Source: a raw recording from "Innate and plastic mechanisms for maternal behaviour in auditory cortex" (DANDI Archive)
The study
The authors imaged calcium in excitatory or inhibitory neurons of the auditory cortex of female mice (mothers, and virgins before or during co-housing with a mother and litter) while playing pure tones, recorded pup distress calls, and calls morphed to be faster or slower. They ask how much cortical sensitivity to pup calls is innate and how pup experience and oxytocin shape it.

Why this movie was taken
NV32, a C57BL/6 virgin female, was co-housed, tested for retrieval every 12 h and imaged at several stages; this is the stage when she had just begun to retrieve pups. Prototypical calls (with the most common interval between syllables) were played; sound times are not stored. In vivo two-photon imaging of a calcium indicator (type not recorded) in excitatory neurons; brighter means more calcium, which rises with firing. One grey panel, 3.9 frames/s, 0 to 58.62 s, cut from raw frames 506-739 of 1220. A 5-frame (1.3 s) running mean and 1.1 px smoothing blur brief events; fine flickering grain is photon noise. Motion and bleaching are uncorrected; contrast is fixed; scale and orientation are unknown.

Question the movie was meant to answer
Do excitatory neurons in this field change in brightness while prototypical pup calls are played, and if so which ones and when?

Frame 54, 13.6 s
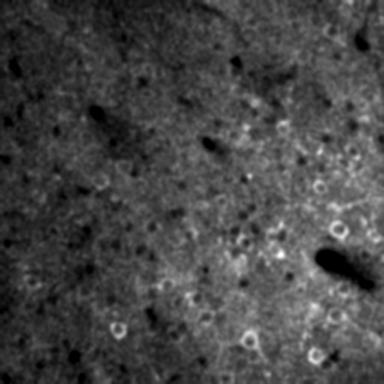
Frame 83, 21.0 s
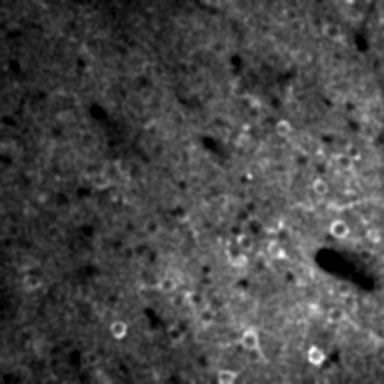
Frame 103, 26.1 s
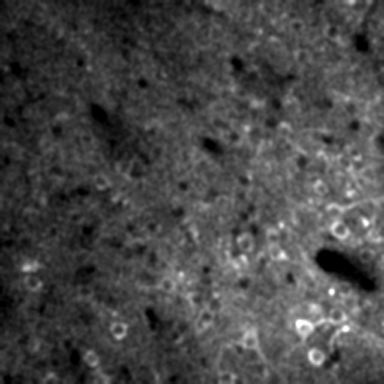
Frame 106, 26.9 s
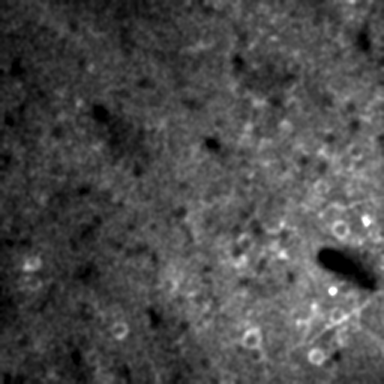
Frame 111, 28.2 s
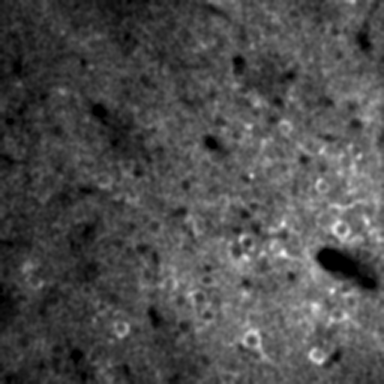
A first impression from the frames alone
Hidden comb of about 7.9 s: most joint flares fall on one time grid, and other cells peak in the slots the pair skips. The summary rejected a fixed rhythm because intervals ran from under 4 to 12 s. With the weak 38.8 s flare included, the flares at 7.4, 14.9, 30.7, 38.8 and 46.8 s sit near multiples of about 7.9 s; those near 2 and 27 s fall off it. The slots without a clear joint flare are not empty: near 22.9 s the lower-right ring and its bottom-edge companion peak (23.0-23.5 s), and near 54.5 s the neuron below the branching cell and the compact structure right of the small ring peak. The 38.7 s slot also holds the onset of firing in the neuron below the branching cell. A repeating external drive, such as call trials, that recruits different cells each time would look like this. The grid was chosen after seeing the events, so chance is a serious alternative.

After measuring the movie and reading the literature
The hidden 7.9-second rhythm is probably chance
Five of seven flares in one group of linked structures sit near multiples of 7.9 seconds, but only 12 of 58 brightenings in other parts of the field come within a second of that beat, fewer than chance would give, so a hidden schedule is not supported and a lucky alignment is more likely.

The tests that would decide this cannot be run: the rest of the raw recording and the sound times are not available. The main test that could be run came out against the claim.

The claim is that compact bright structures near the large vessel flare on a 7.9 s grid, and that other neurons fill the slots they skip, as if unseen calls drove different cells each time.

The flares are real. After registration two structures brighten together at about 2, 7.4, 15.1, 27.2, 30.7 and 46.8 s, with a rise at 38.8 s clear only in the lower one. Five of these seven fit a 7.85 s grid within a quarter second. The two at 27-31 s overlap lateral shifts of up to 2.5 px.

They are close to one witness. Six blobs follow the upper structure (peak r 0.76-0.99); that they are one cell is inferred. With the period free, random trains match five of seven in about 30% of cases at half a second and 3-4.5% at a quarter second, a tolerance and an event set chosen after looking. Without the weak flare, P is 0.30-0.34; without the moving epoch, four of five, P=0.125.

Other sources do not share the grid: 12 of 58 peaks fall within a second of it, where about 15 are expected (p=0.81), and the test would usually notice a 20% locked fraction. The skipped slots hold six peaks, no more than 22% of equally spaced slot pairs do.

Some results lean the other way. Leaving the phase free, non-pair peaks give p=0.08 at 7.85 s. Two other movies reach uncorrected p of 0.04-0.05 in one analysis, not after masking motion; the tone-train movie reached 0.019 in one analysis and 0.059 with a proper null. In the same field and session, three of five flares of the same pair are near-multiples of 7.8 s apart, not significant (p=0.2-0.4).

The method finds locking near 10.7 s in the tone-train movie. That period gives a hint in the main movie, but p=0.06 when each population event counts once, and nothing in the same-field recording.

Averaging keeps 96% of such a rhythm, so it did not create it. The short excerpt, with about seven slots, makes chance fits easy.

That different cells answer repeats of a sound is already described (PMC12685297); nothing established here is new. I judge chance alignment of one source's irregular flares about 80% likely. Any link to calls is untested.

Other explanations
1. A 7.9 s call clock recruiting different cells, about 5%. For: pair spacings of 7.7, 15.6 and 16.1 s; the adverse results listed above. Against: 12 of 58 other peaks within 1 s (chance 25%); no repeat in the same field. The 32 kHz train movie, same method, locks near 10.6-10.8 s (VS 0.65-0.72, p<0.001 per source; p=0.10 when each population event counts once). Whether call runs use that interval is unknown.
2. A clock near 10.4-10.6 s driving part of the non-pair activity, about 15% (it can coexist with the main explanation). For: main-movie peaks VS 0.31, p=0.007; moving epochs masked, 41 peaks, VS 0.52, p<0.001. Against: 14 population events, p=0.06; rec_15980857 p=0.68; pair VS 0.36. Synchrony between cells inflates per-source p. A lead only.
3. Motion or focus artefact, about 5% for the pair flares as a whole. Lateral shift up to 2.5 px at about 27-32 s and at the end, with bright dots appearing upper left. Flares at 7.4, 15.1 and 46.8 s have little lateral motion. The 27.2 and 30.7 s flares, and upper-left partners, are less secure; axial focus was not measured.
4. An intrinsic rhythm of this source near 7.9 s, about 8%: seven plus five events cannot exclude it; off-grid flares at 2 and 27 s, and 4 and 25 s in the second movie, oppose it.
5. Processing. The five-frame mean blurs timing over 1.3 s but keeps 96% of a 7.85 s rhythm, so it neither makes nor hides one; it makes a 0.25 s tolerance generous to read into. Excerpting 58.6 of about 312 s leaves only about seven grid slots, which makes chance fits easy. Single plane, no projection.

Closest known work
Nearest, PMC12685297 (passages opened): repeats of the same sound activate different ensembles in mouse auditory cortex. Same: the proposed recruitment of different cells on each repeat. Differs: sound times known there. Nothing established here is left as new; only an unproven grid.
PMC6968873 (passages opened): modules in spontaneous correlated activity of mouse auditory cortex. Same: co-active groups under two-photon imaging. Differs: no time grid tested.
PMC13321355 (passages opened): pup-call playback and maternal experience; bouts 1 s apart; no two-photon trial clock found.
PMC8387235 (methods terms searched): cites the source paper; no interval found.
PMC6737089, PMC11538960 (openings in search only): sound-evoked activity; not opened.

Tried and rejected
Free-period vector strength on seven flares (p=0.15). All-source period scan in six movies (main best 10.35 s, p=0.13). Holdout with onsets: 24% and 16% within 1 s against 24-25% expected. Global brightness spectra: no power at 7.85 s in main. Phase carried to rec_15980857 by raw frame number, assuming start-locked schedules (unproven): sources 16-22% within 1 s against 25.5%, pair four of five off by 2.0-2.6 s. 10 s clock in main p=0.011. Tests of skipped-slot filling and of the pair without moving epochs.

